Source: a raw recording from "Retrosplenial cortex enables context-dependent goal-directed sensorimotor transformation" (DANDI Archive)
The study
Thirsty head-fixed mice learn to lick for water within 1 s of a 3 ms whisker deflection, but only in one of two background noises, which alternate every 20 trials. Licking after a 10 ms tone is always rewarded. The authors ask how context changes cortical activity flow from sensation to movement.

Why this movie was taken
One of many sessions, not chosen for its content. Awake mouse PB173, widefield view of left dorsal cortex through the skull; no single cells. jRGECO1a (line inferred): brighter means more population calcium, but blood volume and movement also alter brightness. One dF/F panel, each pixel's 25th percentile subtracted, -3.6% (black) to +8.8% (white); no haemodynamic or motion correction. Anterior right, lateral up, midline at bottom. Approximate atlas positions (x, y, %): whisker S1 (36,42), S2 (34,26), tongue/jaw M1 (74,52), whisker M1/M2 (70,81), retrosplenial (43,90). 200 frames, 0.15 s each (15 raw frames averaged), 0-29.85 s; pixels 27.8 µm, image enlarged 2x. Pink noise (whisker unrewarded): whisker deflections 2.9 and 19.7 s (first licks ~3.2 and ~20.0 s, no water); no-stimulus trials 10.0 and 28.1 s (no lick response). Other movements unlisted.

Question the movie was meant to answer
Does cortical fluorescence change around whisker deflections, licks and no-stimulus trials in this context, and where and when?

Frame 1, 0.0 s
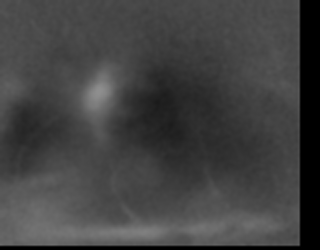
The dorsal cortex of an awake mouse is filmed here through the skull, so each point pools calcium in many neurons and their processes, reported by jRGECO1a. A whisker deflection normally sends spikes through brainstem and thalamus to the barrels of whisker S1, which excite S2 and whisker motor cortex; tongue/jaw M1 helps drive licking. The mouse must also use the background noise to decide whether a whisker deflection is worth a lick. In this pink-noise block it earns no water, so the test is how far activity travels from sensory toward motor areas when the mouse licks anyway, and when no stimulus comes.

Nearly three seconds before the first deflection, the cortex is already unevenly active. A compact focus at whisker S1, on its side toward S2, stands roughly 3% above its own low baseline, probably spontaneous activity or input from self-generated whisking, though no whisker record confirms this. Cortex between whisker S1 and tongue/jaw M1, and a posterior patch probably in visual cortex, sit below baseline, so no broad licking-like activation is evident. The raised midline band adjoins retrosplenial cortex but may partly reflect blood in the sagittal sinus, as the thin vessel-shaped lines also suggest.

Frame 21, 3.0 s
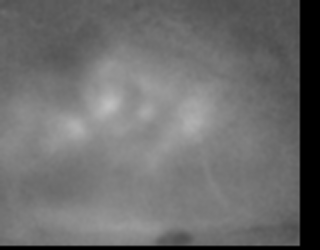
In the step that begins about 0.1 s after the deflection and ends just before the first lick near 3.2 s, whisker S1 and S2 brighten together, probably because thalamic input has just excited the barrels and activity spreads to S2. The evoked part is modest: whisker S1 had already climbed to about 3% above its baseline in the two preceding steps and now peaks at 5-6%, while S2 gains about 2%. A second focus posteromedial to S1, probably in parietal or higher visual cortex, reaches nearly 5% but already stood at about 4%.

The cortex was far from quiet beforehand. A patch anterior to whisker S1, probably face S1 or the front of the barrel field, flashed to about 7% at 0.15 s. Tongue/jaw S1 and its border with forelimb cortex have been active on and off since about 1.1 s, passing 4% at 1.8 s together with whisker S1, as self-generated jaw and whisker movement could cause.

Retrosplenial cortex and whisker M1/M2 also gain about 2% in this step, so at this sampling S1 cannot be said to lead them; tongue/jaw M1 gains less than 1%. The medial rise may reflect lick preparation or a startle-like movement. A frontal vessel sharpens slightly, so brain motion may add to it; blood-volume changes evoked by the deflection are usually slower.

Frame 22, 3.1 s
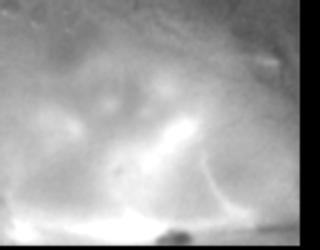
Within a single 0.15 s step around the first lick (~3.2 s), activity goes from a pattern centred on whisker cortex to one involving nearly the whole dorsal cortex. The strongest lateral response is an oblique band medial to tongue/jaw S1 that runs posteromedially, probably through forelimb and hindlimb sensorimotor cortex. It passes the top of the scale, about 8.8% above baseline, so the mouse is probably moving its body as well as its tongue. Medial cortex rises by roughly 5%, and retrosplenial cortex saturates.

Whisker S1 gains less than 1% and no longer stands out. Whisker M1/M2 rises by nearly 5% and tongue/jaw M1 by about 2.5%, neither as a separate peak. The limb areas and tongue/jaw M1 therefore make most of their rise after whisker S1 has made its own, which fits sensory input followed by movement-related activity but does not show that S1 drove it. In a delayed-lick version of this task, most of the cortex-wide activation was ascribed to preparatory movements (PMC8285666).

The rise is fast for stimulus-evoked blood flow. However, vessels and small marks at the lateral edge also brighten, so brain movement probably adds to it, especially near the midline sinus.

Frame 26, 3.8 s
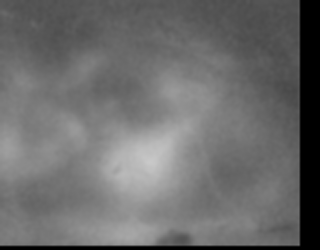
The broad activation breaks up after the first lick, leaving mainly limb and trunk sensorimotor cortex active, probably through movement commands and sensory feedback from the body. Most of the cortex falls steadily, but the oblique limb band dips slightly at 3.3 s and then saturates again at 3.5 s over a somewhat larger area. This second, local pulse cannot be explained by a whole-field brightness change and suggests renewed limb or postural movement, though none was recorded. Its peak then shifts posteromedially, probably from forelimb toward hindlimb and trunk cortex, and by 3.8 s falls to about 6%.

A focus lateral to this band, between whisker S1 and tongue/jaw S1 and so probably in nose or lip S1, brightens at 3.3 s and fades afterwards, as expected if tongue or lip contact drives it. Whisker S1 is down to about 2%, and tongue/jaw M1 and whisker M1/M2 also fall without separate peaks.

The midline signal and vessel outlines fade together over about 0.6 s, which supports a motion or blood contribution to the earlier retrosplenial saturation.

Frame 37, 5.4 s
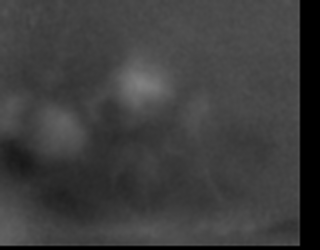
The limb and trunk response ends, and activity moves to lateral face sensorimotor cortex, probably because the mouse has shifted from body movement to mouth or face movement, possibly more licking, although none is recorded. The limb focus is largely gone by 4.3 s, while cortex anterior to whisker S1, probably its nose or lip representation, rises to about 5% by 4.5 s. At 4.8 s this activity spreads forward into tongue/jaw S1, which reaches nearly 4%, with a weak extension of about 2% in tongue/jaw M1.

It collapses by 5.1-5.3 s as a separate posterior focus, probably in visual or parietal association cortex, rises to nearly 4%. By 5.4 s that focus is fading and the face focus has partly returned. These opposite changes argue against whole-field motion and suggest local spontaneous or movement-linked bursts.

Whisker S1 and both motor areas now sit slightly below baseline, so no sustained response to the unrewarded deflection is visible. The lowest signal, about -2%, lies in posterior cortex just medial to the fading focus, through reduced activity or because delayed blood-volume increases absorb more light.

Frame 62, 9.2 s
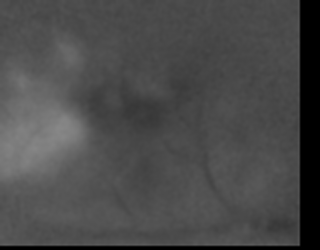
With no trial event scheduled, the cortex swings between widespread low and high activity, probably because the mouse has relaxed into quiet wakefulness, in which neurons fire and fall silent together. The posterior territory, probably visual cortex, alternates first: it drops to about -2.5% at 5.7 s, jumps past 5% at 5.85 s, and flickers again by 6.3 s. Such near step-to-step reversals could be an undersampled rhythm of a few cycles per second; bouts near 5 Hz occur spontaneously in visual and retrosplenial cortex of awake mice (PMC12894671). By 6.75 s the posterior cortex passes the bottom of the scale (-3.6%) while face S1, anterior to whisker S1, stands above 3%.

The deepest trough follows at 7.65 s, when about a quarter of the imaged area, from face and whisker S1 through limb to frontal motor cortex, lies at or beyond the bottom of the scale, sparing a posteromedial strip. At 8.0 s the low state covers limb, motor and posterior cortex instead, and face S1 stands out at nearly 3%, perhaps through small mouth or nose movements.

The trough then flips into a broad medial and frontal rise: by 8.4 s retrosplenial cortex reaches about 5.5%, hindlimb and whisker M1/M2 cortex about 4%, and tongue/jaw M1 3%. This may accompany an unrecorded movement; midline outlines sharpen, so motion contributes. Opposite regional changes argue against whole-field motion, and the quick reversals make blood volume alone unlikely. By 9.2 s posterior cortex leads at roughly 3%.

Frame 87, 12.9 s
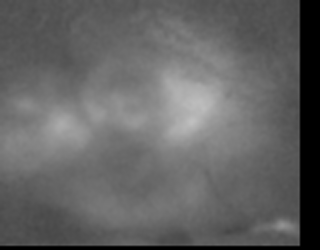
With no deflection and no recorded lick, the cortex continues its spontaneous swings through the no-stimulus trial at 10.0 s. Visual cortex peaks at about 5% at 9.8 s and stays raised at 10.4 s while frontal motor cortex falls to about -3%. At 10.5 s the pattern flips: face S1, anterior to whisker S1, flashes to about 6% as visual, posteromedial and limb cortex drop below baseline. By 10.8 s a broader rise joins whisker S1, face S1, medial cortex and weakly the motor areas. These events fall 0.5-0.8 s after trial onset, but the mouse had nothing to sense then, and similar face flashes come without any trial, so a trial-evoked response is doubtful.

By 11.1 s a trough covers most of the cortex, deepest in face S1, sparing a medial patch, probably hindlimb/trunk or parietal cortex. At 11.7 s face S1 is back at 4-5% while limb cortex stays near baseline. Such opposition suggests local networks alternating in quiet wakefulness.

After a flatter state at 12.3 s, tongue/jaw S1 and its border with forelimb cortex rise to 5-6% by 12.9 s, with a visual or parietal focus near 4-5%. This lies lateral to the limb band of the first lick, so jaw or mouth movement is more likely than a repeat of that body movement. A bright patch at the anterior midline builds more slowly than the burst, as venous blood would.

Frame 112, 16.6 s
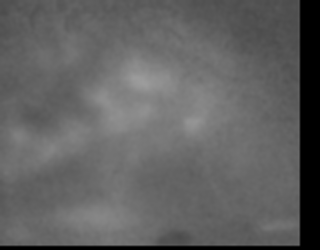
The cortex alternates between sensorimotor bursts and brief posterior silences, without any scheduled stimulus, so these are probably spontaneous and self-movement-linked events. By 13.5 s sensorimotor activity fades and visual cortex drops from about 4% above baseline to 2% below it, with a sharp edge beside whisker S1, which stays above baseline. The visual signal is back above baseline one step later. A deeper silence follows at 14.4 s, when the whole posterior cortex, next to retrosplenial cortex as well, falls in a single step to the bottom of the scale (-3.6%). One step later its posteromedial part peaks at nearly 5%. A blood contribution is possible, but such a rebound is too quick for blood alone; neurons pausing and firing together, perhaps in an undersampled rhythm, fit better.

Face sensorimotor activity continues through that silence, so the two territories change independently. From 13.7 s an arc joins face and whisker S1 to tongue/jaw S1, and face S1 peaks at 6-7% at 14.25 s, as combined whisker, nose and jaw movement could produce. Tongue/jaw S1 and its border with forelimb cortex surge again to about 5% at 15.5 s, then the activity splits into weaker foci by 16.6 s.

The bright patch at the anterior midline comes and goes over a second or so, out of step with these bursts, so whatever moves or fills that vessel cannot alone explain them.

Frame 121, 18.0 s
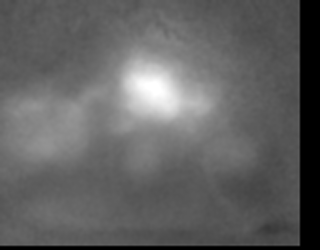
Face S1, anterior to whisker S1, fires an intense local burst with no deflection scheduled, probably because the mouse touches or moves its nose or mouth. A first wave at 17.1 s joins whisker and face S1 to tongue/jaw S1 and its forelimb border, with a separate visual or parietal focus, and peaks near 5-6%. It then fragments: face S1 falls to about 1-2% by 17.6-17.7 s, while whisker S1 keeps about 3-4%, perhaps from whisking.

In the single step to 18.0 s, face S1 climbs from about 3% past the top of the scale, exceeding the whisker S1 peak after the first deflection, and tongue/jaw S1 in front of it jumps to about 5%. Its speed and compact shape fit synchronous calcium entry into many neurons. Brain motion is a poor explanation, because medial cortex stays near baseline and the anterior midline vessel stays dark. Tongue/jaw M1 reaches only 1-2%, so this looks more like sensory input than a broad lick-related activation, although a spontaneous synchronous discharge cannot be excluded without video.

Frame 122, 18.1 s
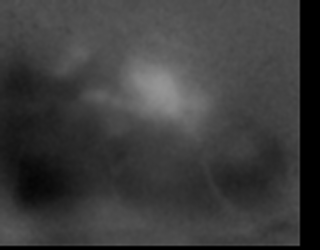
Face S1's burst ends almost as abruptly as it began, and most of the cortex behind and medial to it falls silent, probably because a synchronous volley is followed by a pause in firing. Within 0.15 s, face S1 drops from beyond the top of the scale to about 3.5%, keeping its compact shape. Visual and parietal cortex swing from about 3% above baseline to roughly 2-3% below, and the posteromedial part nearly reaches -3.6%. Medial frontal cortex, near whisker M1/M2, falls below baseline, as tongue/jaw M1 does slightly. Only a weak focus remains near whisker S1.

The posterior trough recalls the 13.5 s silence, suggesting a recurring network state. However, a fall this large probably exceeds jRGECO1a's usual decay, and a thin frontal vessel now shows, so brain motion may contribute more than I allowed at 18.0 s. Retrosplenial and lateral-edge cortex change little, which argues against uniform dimming.

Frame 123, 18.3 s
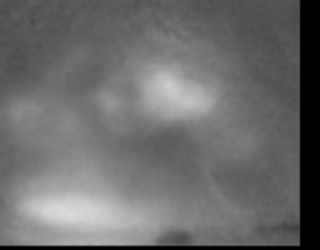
Posterior cortex rebounds from its brief silence into a strong burst, while face S1 reactivates, probably because neurons released from a shared pause fire again together. Within 0.15 s, posteromedial cortex next to retrosplenial cortex swings from about 2% below baseline to roughly 7% above it, in a band parallel to the midline. The retrosplenial cortex in front rises from near baseline to over 4%, and the more lateral posterior cortex that had been lowest, near -3%, regains about +3%. This resembles the one-step rebound after 14.4 s but is stronger, supporting a recurring network swing.

Face S1 returns to about 6% and extends anteriorly, with tongue/jaw S1 again above 5%, perhaps through renewed mouth or nose contact, so its burst had paused rather than ended at 18.1 s. Whisker S1 and visual cortex reach only about 3%, and tongue/jaw M1 and whisker M1/M2 about 2%, so this is not the first-lick pattern.

Lateral cortex barely changes, arguing against uniform brightening. However, dark patches appear along the anterior midline and midline outlines sharpen, so brain motion or sinus blood may exaggerate the medial peak.

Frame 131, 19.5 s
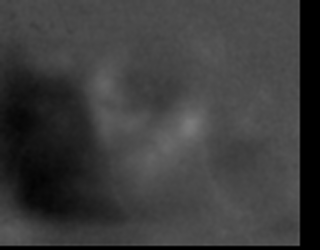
Visual and parietal cortex fall silent together just before the deflection at 19.7 s, probably in a network-wide pause in firing. After near-baseline activity at 19.4 s, most of this territory drops to about -3% within 0.15 s. Small troughs, lateral at 19.1 s and more medial at 19.4 s, may have been earlier local versions. The sharp edge beside whisker S1 recalls 13.5 s, and lateral and frontal cortex stay near baseline, so uniform dimming is unlikely. The drop seems fast for blood volume or jRGECO1a decay, so its cause remains uncertain.

Retrosplenial activity had faded by 18.8 s. Face S1 also quietened, reaching about -2% at 18.9-19.1 s, which fits a post-burst pause, then partly recovered. The posterior silence now comes without a preceding face burst, weakening the link I proposed at 18.1 s.

Whisker S1 and limb sensorimotor cortex are only about 1-2% above baseline, so the deflection will meet a quieter sensorimotor cortex than at 2.9 s.

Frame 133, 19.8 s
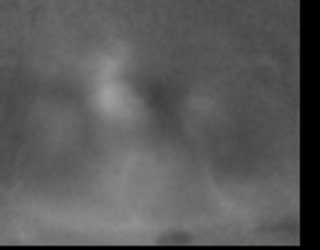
The whisker deflection at 19.7 s probably evokes the sharp response now seen in whisker S1. Roughly 0.1 s after it, S1 has risen by more than 2% to a peak of about 4% above baseline, and S2 beside it gains as much, reaching about 3%, as expected if thalamic input excites the barrels and activity spreads laterally. This repeats the sensory step of the first trial from a quieter start, at a somewhat lower peak, and before the first lick near 20.0 s.

The posterior silence had already lifted to about +1.5% one step earlier, before S1 surged, so that rebound looks spontaneous rather than driven by S1.

The border of tongue/jaw S1 and forelimb cortex, high before the first deflection, stands at only about 1% here, so the S1 response does not depend on it. Tongue/jaw M1 stays near baseline. Medial cortex does not wait for S1: in the same step retrosplenial cortex gains about 3%, whisker M1/M2 about 2% and hindlimb or trunk cortex about 1%. This could be rapid sensory spread, arousal or movement preparation, but a frontal vessel sharpens and dark anterior midline patches appear, so brain motion or blood contributes.

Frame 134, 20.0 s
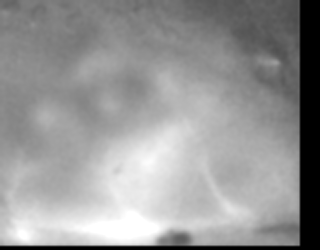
The second whisker-evoked lick recruits the cortex as the first did, with a response centred on whisker S1 and medial cortex giving way to broad activity, probably from movement commands, bodily feedback and arousal. Within 0.15 s, around the first lick near 20.0 s, an oblique band through limb and trunk sensorimotor cortex climbs from about 1-2% to 7-8%, and retrosplenial cortex saturates. Whisker M1/M2 reaches 6-7% and tongue/jaw M1 about 5%, neither as a separate peak, tongue/jaw M1 from near baseline.

Whisker S1 gains only about 1% and is now overtaken, so again limb cortex and tongue/jaw M1 make nearly all their rise after S1 has responded. Forelimb cortex had been quiet one step earlier, so this activation does not depend on the sustained pre-stimulus activity seen in the first trial. Preparation and execution cannot be separated at this sampling.

The far anterolateral cortex rises little, so brightening is not uniform, but sharper vessel outlines and a bright lateral mark suggest that brain motion or blood again inflates the signal, especially beside the midline.

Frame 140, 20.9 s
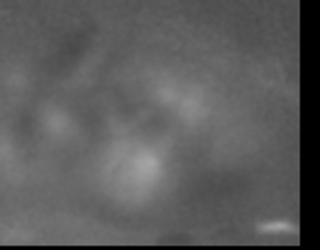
After the second lick the cortex repeats the sequence of the first trial, which suggests a stereotyped lick-related movement with sensory feedback rather than chance fluctuation. Mouth S1 brightens briefly at 20.1 s, as tongue or lip contact would produce. The oblique limb band then saturates at its anterolateral, probably forelimb, end at 20.3 s, again about 0.3 s after the first lick. Vessel outlines and the retrosplenial signal are already fading by then, so brain motion cannot explain this local peak.

The anterolateral end then dims fastest, leaving hindlimb or trunk cortex at about 4-5% by 20.9 s. This may reflect different decay rates rather than activity travelling along the band, a caution that also applies to the shift I described at 3.8 s.

Whisker S1 and tongue/jaw M1 are back to about 1%, and whisker M1/M2 is near baseline, so the unrewarded deflection again leaves no sustained response there. Weak foci reappear in mouth S1 and just medial to it, perhaps through continued mouth or forelimb movement.

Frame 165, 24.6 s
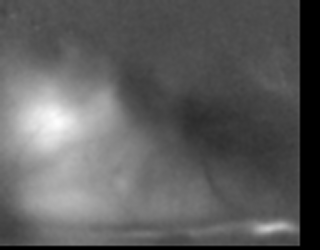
The mouse's cortex leaves the lick-related state for large spontaneous swings, with no stimulus scheduled. Limb and trunk activity is gone by 21.5 s, leaving weak foci in visual and face cortex and near tongue/jaw M1. Between 21.8 and 22.5 s visual and parietal cortex repeatedly dip 1-2% below baseline, with an edge beside whisker S1, and by 22.8 s they stand at about 5%.

Tongue/jaw S1 then bursts: it reaches about 5% at 23.25 s, nearly 8% at 23.55 s and 6% at 23.85 s, falling back between the peaks, and tongue/jaw M1 follows the same ups and downs to about 5%. Jaw or tongue movements would engage just these areas, and a movement rhythm faster than the sampling could produce the alternation, but no lick is recorded and limb and retrosplenial cortex do not saturate.

Most of the cortex dips at 24.0 s. At 24.3 s whisker S1 bursts to about 7%, probably through whisking or contact, exactly as posteromedial cortex falls to the bottom of the scale (-3.6%). By 24.6 s visual cortex nearly saturates and activity spreads medially, while tongue/jaw S1 and frontal sensorimotor cortex fall below baseline.

Posterior silence thus comes both without a strong somatosensory burst, as at 22.1 s, and together with one, as at 24.3 s, which fits a recurring network state more than a simple after-effect of face activity. A vessel patch at the anterior midline stays bright throughout, but uniform brightening cannot explain opposite changes.

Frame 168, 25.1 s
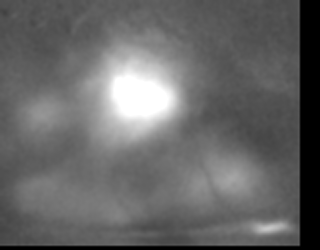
Face S1 and whisker S1 burst together with no deflection scheduled, probably because the mouse moves its nose, mouth or whiskers, or touches something. At 24.8 s the face patch just anterior to whisker S1 lies near baseline, sharply bordered by active posterior and medial cortex. By 24.9 s it reaches about 6-7%, and by 25.1 s it exceeds the top of the scale. Whisker S1 itself climbs to nearly 8% and S2 to about 5%, so whisker cortex is now more active than after either deflection. Many neurons must be firing almost together, as in the 18.0 s burst, but over a larger area.

This time a frontal focus, between tongue/jaw M1 and whisker M1/M2, joins at 24.9 s and reaches about 4%. Sensory and motor cortex are reciprocally connected, so linked sensorimotor activity is plausible, but 0.15 s steps cannot show which led.

Visual cortex falls from about 8% to 3%, while medial limb or trunk cortex dips and partly recovers. The anterior midline vessel stays similarly bright throughout, so brain motion explains this switch poorly; tongue/jaw M1 near baseline also argues against a repeat of the lick pattern.

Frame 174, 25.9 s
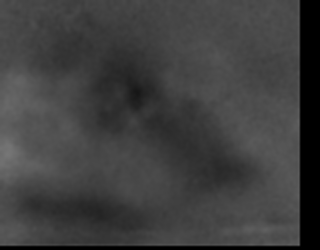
The face and whisker S1 burst gives way to broad frontal and medial activation, probably because the mouse moves or is aroused, and then to a pause. Face S1 stays saturated through 25.2 s while far posterior cortex dips below baseline. Within 0.15 s the burst falls to about 6-7%, as retrosplenial and medial frontal cortex climb to about 6-7%. Tongue/jaw M1 also rises, to 4% by 25.5 s, so my contrast with the lick pattern at 25.1 s held only for that moment. A local-to-broad sequence thus needs no whisker deflection, although the limb band reaches only about 4% and never saturates. A frontal vessel turns from dark to bright, so motion or blood inflates the medial part.

A compact focus anterior to the burst, perhaps nose or lip S1, outlasts the rest until 25.8 s. By 25.9 s the former burst sites in face S1 and frontal cortex, with retrosplenial cortex, lie about 1-2% below baseline, fitting post-burst inhibition. Delayed blood-volume increases could deepen these troughs; lateral cortex stays near baseline.

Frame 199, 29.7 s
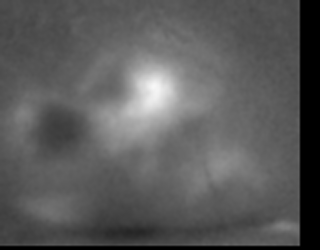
The cortex spends the second no-stimulus trial in the same large swings that came before it, so spontaneous or self-movement-linked activity probably explains most of what appears, and no stimulus response is needed. The pause deepens first: at 26.1-26.4 s face, whisker and tongue/jaw S1 lie about 2-3% below baseline. Face S1 then rises to about 5% by 27.2 s while medial limb and trunk cortex falls below baseline. By 27.9 s visual cortex is high, and tongue/jaw S1 and the cortex toward tongue/jaw M1 are down to almost -3%.

About 0.4 s after trial onset at 28.1 s, a band from face S1 to tongue/jaw S1 reaches roughly 5%, with posteromedial cortex near 4%. Limb cortex reaches only about 2% and no lick is recorded, so this is not the lick pattern. The first no-stimulus trial showed a comparable face rise 0.5 s after its onset, but the mouse had nothing to sense in either, and face S1 makes such rises every second or two between trials, so chance could place one there.

By 29.7 s face S1 nearly saturates, with a frontal focus of about 3%. Visual cortex, near 4-5% at 29.1 s, and posteromedial cortex had already fallen below baseline at 29.6 s, one step before the burst. The face and frontal pairing repeats the 25.1 s arrangement, suggesting a recurring face-movement and network state.

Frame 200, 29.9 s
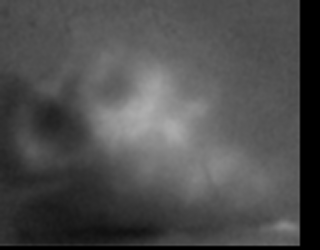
Face S1's burst breaks up and the cortex behind it falls silent again, probably because a synchronous volley ends in a pause. Within 0.15 s, face S1 drops from near saturation to 4-5%, while a new focus of similar strength appears posteromedially in forelimb sensorimotor cortex, perhaps through forelimb movement. Visual cortex falls further below baseline, to about -2% at its lowest, and retrosplenial cortex and its surroundings fall to around -2 to -3%. This resembles the 18.1 s pairing, but the posterior cortex had also been low one step before the burst, so it seems to alternate rather than simply follow face activity. Lateral cortex and the bright anterior midline vessel barely change, so brain motion alone is unlikely, although the drop is fast for jRGECO1a decay.

As the recording ends, both deflections have been followed by a local rise in whisker S1 and S2, with retrosplenial cortex and whisker M1/M2 rising in the same step, and then by the much larger lick-related activation of limb cortex and tongue/jaw M1. Neither no-stimulus trial gave a response that stands out from the spontaneous swings. Two trials of each kind in one context cannot show how background noise gates this flow.

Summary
In the mouse, whisker signals reach whisker S1 through brainstem and thalamus, and cortical networks can link them to licking. After the deflections at 2.9 and 19.7 s, whisker S1 and S2 each rose by about 2% at 3.0 and 19.8 s; in the first trial S1 was already climbing before the deflection. Retrosplenial cortex and whisker M1/M2 rose in the same step. Around the first licks, at 3.1 and 20.0 s, activity spread strongly across limb, trunk, motor and retrosplenial cortex, probably through movement, sensory feedback and arousal. The forelimb end of the limb band peaked at 3.5 and 20.3 s; by 20.9 s only a hindlimb or trunk focus and weaker patches remained.

Between trials the cortex swung spontaneously or with unrecorded movements. Face S1 burst repeatedly (0.15, 10.5, 14.25, 18.0, 25.1 and 29.7 s), tongue/jaw S1 at 23.3-23.9 s, and whisker S1 at 24.3 and 25.1 s. Posterior cortex fell silent at 6.75, 13.5, 14.4, 18.1, 19.5 and 24.3 s, and at 7.65 s about a quarter of the imaged cortex dropped together. The broad rises at 8.4 and 25.4 s show that medial and frontal activation also comes without a deflection. Motion and blood probably inflated some midline signals.

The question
Partly. Fluorescence changes around both deflections and licks: whisker S1, S2, retrosplenial cortex and whisker M1/M2 rise together in the first step (3.0, 19.8 s), and limb cortex and tongue/jaw M1 make most of their rise in the next (3.1, 20.0 s). Tongue/jaw M1 and whisker M1/M2 form no separate peaks. In both no-stimulus trials (10.0, 28.1 s) face S1 rises 0.4-0.5 s after onset, but similar rises come every second or two, so this is probably chance. In companion recordings, the same mouse shows a similar sequence around a rewarded lick. Another mouse, which did not lick to a deflection, shows only about 1% in whisker S1 and S2 and no broad rise, but a broad rise when it licks to a tone; this ties the large rise to licking. A calcium-insensitive control without licks shows no step above about 1.5% in these regions, so it cannot rule out lick-related motion. Two trials of each kind, 0.15 s sampling and uncorrected motion and blood signals cannot separate preparation from execution or establish that S1 drives motor cortex. Without the rewarded context, the movie cannot show a context effect.

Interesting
1. Face S1 bursts without scheduled stimuli at 18.0, 25.1 and 29.7 s exceed the deflection responses in whisker S1, and at 25.1 s whisker S1 itself does so. Self-generated nose, mouth or whisker contact could drive them, or spontaneous synchrony, including an abnormal interictal-like discharge as seen in some GCaMP6 mouse lines (PMC5604087). The local bursts are certain, their cause is not. Face video, electrode recordings and trigeminal nerve block would test this.

2. Visual and parietal cortex repeatedly falls and rebounds within one or two 0.15 s steps (5.7-5.85, 14.4-14.55, 18.1-18.3, 19.5-19.65 s), often with a sharp edge beside whisker S1. It could be an undersampled rhythm: bouts near 5 Hz occur in visual and retrosplenial cortex of awake mice (PMC12894671). The swings are certain and much larger than in the calcium-insensitive control, so a neural origin is likely; the rhythm is a guess, and the drops are fast for an indicator with a half-decay of about 0.4 s (PMC4846379). The original 100 Hz frames, electrode recordings and eye video would test it.

3. The forelimb end of the limb band peaks about 0.3 s after both first licks (3.5, 20.3 s), as midline signals fade; in the first trial it dips and brightens again, in the second it climbs steadily. It could reflect a stereotyped postural or forelimb movement accompanying licking. The same mouse shows a similar late peak around a rewarded lick, so confidence is moderate. Paw and body tracking across many licks would test it.

